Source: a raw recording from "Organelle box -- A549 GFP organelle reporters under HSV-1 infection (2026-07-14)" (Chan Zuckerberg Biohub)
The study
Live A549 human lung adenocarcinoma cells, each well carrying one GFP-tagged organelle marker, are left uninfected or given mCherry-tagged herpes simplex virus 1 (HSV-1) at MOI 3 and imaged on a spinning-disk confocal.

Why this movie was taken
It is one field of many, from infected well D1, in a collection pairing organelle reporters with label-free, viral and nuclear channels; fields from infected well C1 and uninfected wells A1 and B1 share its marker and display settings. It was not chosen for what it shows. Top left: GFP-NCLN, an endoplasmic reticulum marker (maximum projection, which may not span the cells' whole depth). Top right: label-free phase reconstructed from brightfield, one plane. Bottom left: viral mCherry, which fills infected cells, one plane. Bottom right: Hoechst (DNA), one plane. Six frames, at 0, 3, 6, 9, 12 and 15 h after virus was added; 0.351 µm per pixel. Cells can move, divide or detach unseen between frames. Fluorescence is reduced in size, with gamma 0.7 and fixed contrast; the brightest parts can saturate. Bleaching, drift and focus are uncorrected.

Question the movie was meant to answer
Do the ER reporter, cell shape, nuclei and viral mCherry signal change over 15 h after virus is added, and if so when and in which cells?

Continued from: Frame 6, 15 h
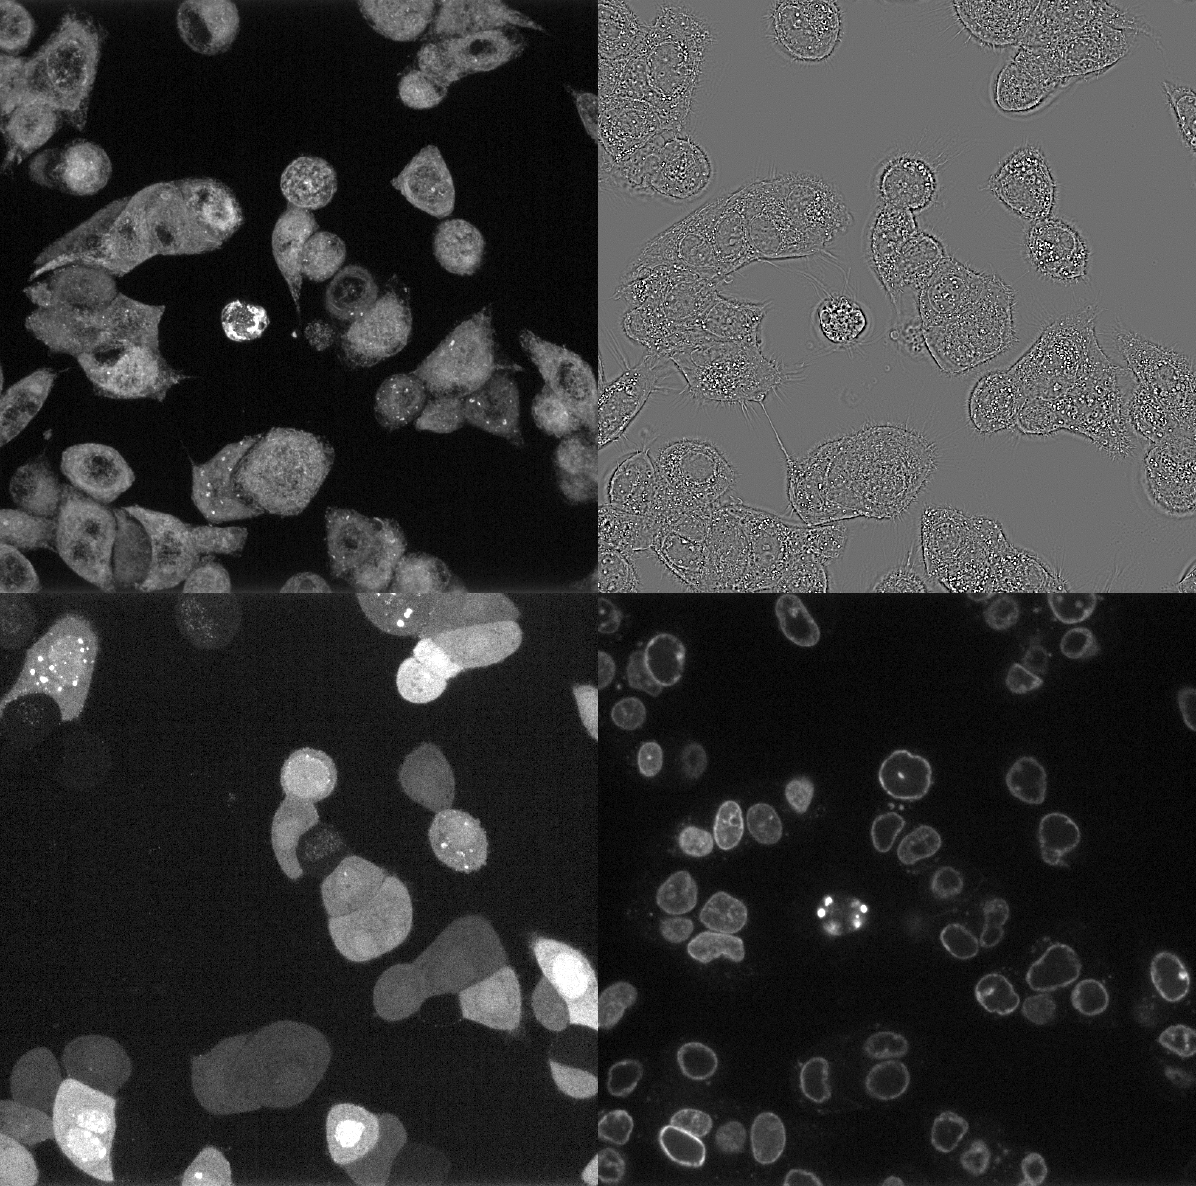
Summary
HSV-1 is known to deliver its DNA to the nucleus, express genes in waves, displace host chromatin as it replicates and use the ER to make its glycoproteins. In these A549 cells that programme unfolded out of step. At 0 h the cells were spread in islands with textured nuclei and no viral mCherry. By 3 h free-edge cells had rounded, and five or six showed faint mCherry. By 6 h some sixteen to eighteen were positive, the brightest with DNA rims around emptied nuclei; by 9 h nearly thirty were. mCherry then intensified to 15 h, gathering in some cells as spots, probably sites of replication, assembly or trafficking, and in others across the nucleus. Islands broke up, although uninfected-looking cells also retracted. Two pairs of neighbours came to share one outline evenly filled with mCherry, probably by fusion, while most infected neighbours kept sharp boundaries. One mCherry-negative cell died, apparently by apoptosis, between 6 and 9 h. New faint cells still appeared at 15 h, while the left-central island stayed negative. The ER mostly followed cell shape.

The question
The movie largely answers this. Viral mCherry clearly rises from 3 h, first in rounded free-edge cells, then in more cells through 15 h. Nuclei change too: a few rims appear at 3 h and from 6 h they track mCherry increasingly well, while the negative left-central island keeps textured nuclei. Uninfected fields from A1 and B1 almost never show such rims, though focus can still mislead for a single nucleus. Cell shape changes from 3 h: cells cover about 71% of this field at 0 h and 40% at 15 h, whereas in the two uninfected fields they stay spread and expand from about 60% to 80%. Retraction of mCherry-negative cells here may therefore be undetected infection or a response to infected neighbours. NCLN shows no consistent infection-linked remodelling. It dims by about 40% by 15 h, equally in positive and negative cells, against 20–25% in the two uninfected fields. Part is therefore probably bleaching; the rest could be host shutoff or cell retraction, and does not follow mCherry cell by cell. Coarse NCLN in one strongly infected round cell at 15 h is only suggestive.

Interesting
First, the left-central island remained mCherry-negative as a group, although random infection at an effective MOI of 3 would spare only about 5% of cells. Cell junctions may hide entry receptors, or neighbours may share an interferon response, although single-cell work finds antiviral signalling only in rare, abortively infected cells (PMC6570482). The clustering is clear, the cause a guess. Staining for nectin-1 and incoming capsids, or blocking JAK signalling, would separate these.

Second, several dim cells at 15 h carry fine mCherry specks inside their nuclei, as one cell did at 3 h and another at 9 h. The specks therefore look like an early stage that each cell enters on its own clock, probably young replication foci, rather than arriving progeny particles. Whether the late cells were infected in a second round remains open. Confidence is moderate; ICP8 staining would identify the specks, and neutralising antibody added after entry would test a second round.

Third, three cells had a hollow nucleus while mCherry was absent or barely detectable: a round mid-island cell at 3 h, a small cell at 6 h and a rounded cell at 9 h. All lay in mCherry-positive outlines three hours later. Nuclear remodelling may therefore reveal infection before the reporter does. Confidence is moderate, given one focal plane; z-stacks with ICP4 and ICP8 staining would test this.

